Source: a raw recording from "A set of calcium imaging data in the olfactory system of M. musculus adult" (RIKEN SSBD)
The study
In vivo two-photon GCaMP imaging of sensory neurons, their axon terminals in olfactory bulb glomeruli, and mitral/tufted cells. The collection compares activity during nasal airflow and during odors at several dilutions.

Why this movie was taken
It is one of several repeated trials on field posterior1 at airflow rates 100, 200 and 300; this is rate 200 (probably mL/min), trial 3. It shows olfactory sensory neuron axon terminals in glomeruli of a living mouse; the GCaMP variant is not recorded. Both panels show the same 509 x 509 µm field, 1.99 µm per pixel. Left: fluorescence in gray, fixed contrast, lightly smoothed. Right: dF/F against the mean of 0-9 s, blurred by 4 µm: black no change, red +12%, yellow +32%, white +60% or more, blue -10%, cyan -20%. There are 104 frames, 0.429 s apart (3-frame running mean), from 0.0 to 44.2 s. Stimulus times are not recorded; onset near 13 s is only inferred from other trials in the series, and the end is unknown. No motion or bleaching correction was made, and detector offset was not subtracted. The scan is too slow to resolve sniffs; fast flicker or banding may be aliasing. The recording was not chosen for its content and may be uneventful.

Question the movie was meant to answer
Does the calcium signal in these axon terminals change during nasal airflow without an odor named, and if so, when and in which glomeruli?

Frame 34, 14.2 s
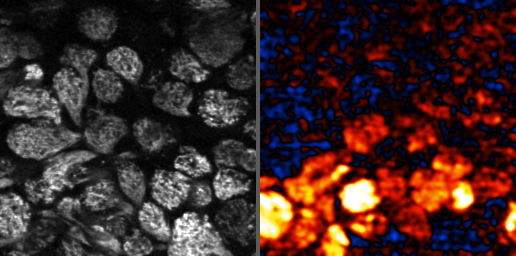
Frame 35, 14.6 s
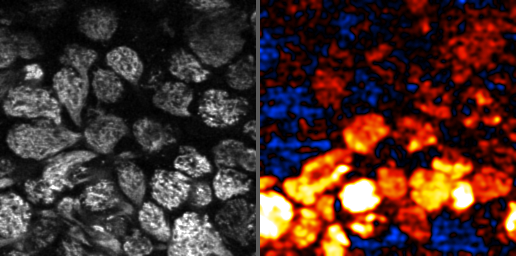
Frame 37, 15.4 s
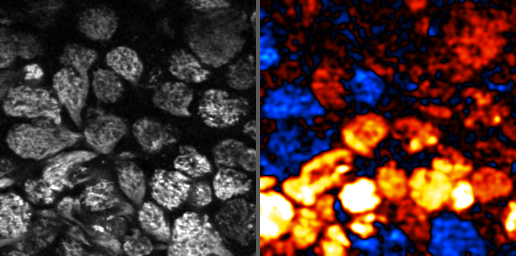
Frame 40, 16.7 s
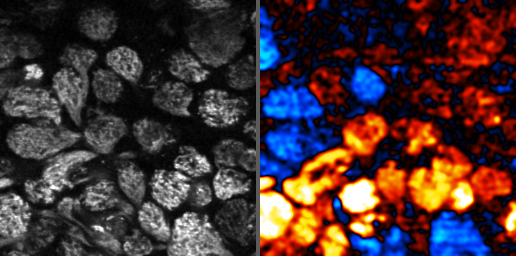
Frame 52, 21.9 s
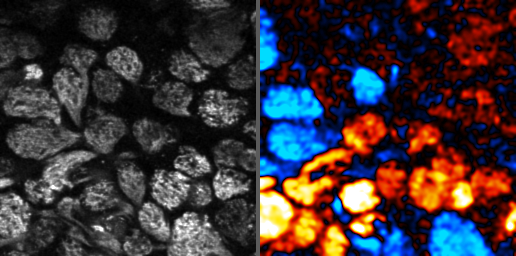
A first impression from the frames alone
A thin dip hugs the most active glomerulus and may be a vessel dilating or tissue being displaced. Seen: a sliver much smaller than a glomerulus falls below baseline from about 14.2-14.6 s, deepens through about 19-26 s, and fades by about 30-31 s, directly beside the largest calcium rise. The notes do not treat it separately. Known: active olfactory glomeruli recruit local blood flow. Inference: a capillary or arteriole widening at the border could displace or shadow labelled axons, giving an unlabelled readout of neurovascular coupling. Alternatives are a thin suppressed axon bundle or a small lateral movement of a bright edge. If vascular, part of the slower glomerular dimming could also include absorption by blood.

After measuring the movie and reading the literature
Thin dimming strip is probably quieted nerve fibres
When air flows through the nose, a thin bright bundle of smell-nerve fibres beside a strongly activated cluster gets about a quarter dimmer, following the same slow course as other fading clusters, so it is more likely quieted fibres than a widening blood vessel, though no vessel label was available to settle it.

Stated first: there is no vessel dye, calcium-insensitive channel or z-stack, so the cause is inferred. The darkening is seen in 6 of 6 movies, but they are one field and one structure.

In the fluorescence panel the sliver is a bright ridge of labelled axons, about 12 by 24 um, brighter at rest than the glomerulus beside it. In this movie it loses 30% at 17-24.5 s against a 3.6% baseline SD, with half-on at 16.3 s and half-off at 30.5 s. The loss is 23-30% across all six movies at rates 100, 200 and 300. It is in the raw-intensity panel, so neither the dF/F colour scale nor its blur produced it; the three-frame average only softens onset.

A vessel pushing in from one side would have to move the right edge at least 0.6 px in simulations with blur up to 2 px. Measured moves during stimulation were at most 0.16 px in 6 of 6 movies. Whole-bundle motion would need 1-1.5 px; measured motion was at most 0.3 px.

Two measurements limit this. The fitted ridge narrowed by 6-12% in 5 of 6 movies, and a symmetric squeeze below the optical resolution could hide from the edge test. Light from excited neighbours filling the flanks is a likely cause of the narrowing, not a proven one. In 100_3, where that light is weakest, amplitude fell to 0.72 while width stayed at 1.01.

The time course favours the neural reading. The sliver correlates 0.93-0.97 with three fading glomeruli in 6 of 6 movies; only 0 or 1 static bright patches per movie do so above 0.8. Adding the adjacent excited glomerulus gains at most 0.03 of R2. But 38-67 of about 250 bright patches per movie share this course, so it marks membership of a widespread fading class, and a shared slow vascular signal is not strictly excluded. Against that, a compartment 9 px away brightens in five movies and dark tissue does not follow consistently. Controls were stable except late in 300_3, where all three fell 8-13% at 25-28 s and one fell 12% during the stimulus.

Best explanation: a thin bundle or patch of sensory axons whose calcium signal falls during airflow, as in other fading glomeruli of this field. The nearest opened paper reports inhibitory odor responses in glomeruli (PMC7335155); mixed glomeruli are also known (PMC6265328). The probable source paper was not readable. What is new is only this one site, and it is not evidence for neurovascular coupling.

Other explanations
Vessel beside the bundle widening from one side, about 3%: contradicted as above. 
Symmetric squeeze below optical resolution, by vessel or tissue, about 5%: not excluded by edges; the 5-of-6 narrowing fits it; weak coupling to the adjacent glomerulus and the unchanged width in 100_3 do not.
Absorption by an overlying vessel, or a slow haemodynamic signal common to all fading areas, about 7%: would dim without moving edges and would be slow, like the 2-s lag seen, and matching other fading glomeruli cannot exclude a shared vascular cause. Against: the left compartment 9 px away is +11% to +30% in the five 200 and 300 movies (-2% in 100_3), and dark tissue does not track the sliver consistently (r -0.41 to +0.65).
Lateral motion, about 1%: needs 1-1.5 px; measured at most 0.30 px whole-field and 0.28 px locally, and 0.3 px predicts at most 6%. The right border shows no bright crescent (-3% to +3% at 17-24.5 s).
Focus shift, about 2%: two bright controls stay within -5% to +2% at 17-24.5 s but no z-stack.
Bleaching or drift: cannot explain recovery. It may add to 300_3, where a third control fell 12% and all three fell 8-13% at 25-28 s.
Presynaptic inhibition versus receptor-level suppression: variants of the neural reading, not distinguishable here.

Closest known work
Nearest opened: PMC7335155 (passages): two-photon calcium imaging of OSN axons; says inhibitory responses were more easily detected in glomeruli than in cell bodies, and cites Inagaki et al. 2020 on OSN inhibition. Same: falling signal in OSN terminals. Differs: odors, not plain airflow, and no sliver.
PMC6265328 (passages): 4.8% of glomeruli in both OMP+/- spH and OMP+/+ GCaMP3 mice contain microdomains; bundles of different brightness converge in mixed glomeruli. Same: sub-glomerular patches behaving differently. Differs: odors.
PMC11021479 (passages): some OSNs decrease with odor mixtures.
PMC13116878 (passages): basal glomerular activity depends on airflow; some glomeruli rose and some fell with air and odor manipulations; cites Iwata 2017.
PMC12506969 (passages): airflow discrimination and bulb inhibition; no OSN-terminal decrease in the passages read.
PMC6597857 (passages): clean-air inhalation can suppress some tufted and mitral cells; different cells.
PMC10717392 (abstract only): olfactory nerve stimulation raises bulb blood flow, so vascular responses exist.
PMC6596515, PMC7444693, PMC4299258: not openable.
Left as new: only the site, a single thin fading patch directly beside excited structures under airflow.

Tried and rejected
One-sided vessel edge motion; rigid and local translation; opposite-border bright crescent; global dimming, not clean in 300_3. Inconclusive: symmetric narrowing, connection to the patch at (108,243). First control ROIs in a check were misplaced by about 25 px in y and replaced in a check. Other results against a tidy reading: one fading reference at (28,128) correlated only 0.56 with the sliver in 100_3 (0.88-0.97 elsewhere); in 100_3 a second reference fell only 7% and the patch at (128,246) did not fall (+0.7%), though it fell 32% in 300_3; in 300_3 the ring around the excited glomerulus dimmed in 7 of 8 sectors at 25.7-28 s (-6% to -32%). So some late dimming there is broader than the sliver.
Processing: 3-frame averaging smooths onset by about 0.4 s but cannot create a 10-s loss; the dF/F colour scale and 4-um blur are not the source because the loss is in the left panel. Light smoothing and optical blur limit the edge tests.

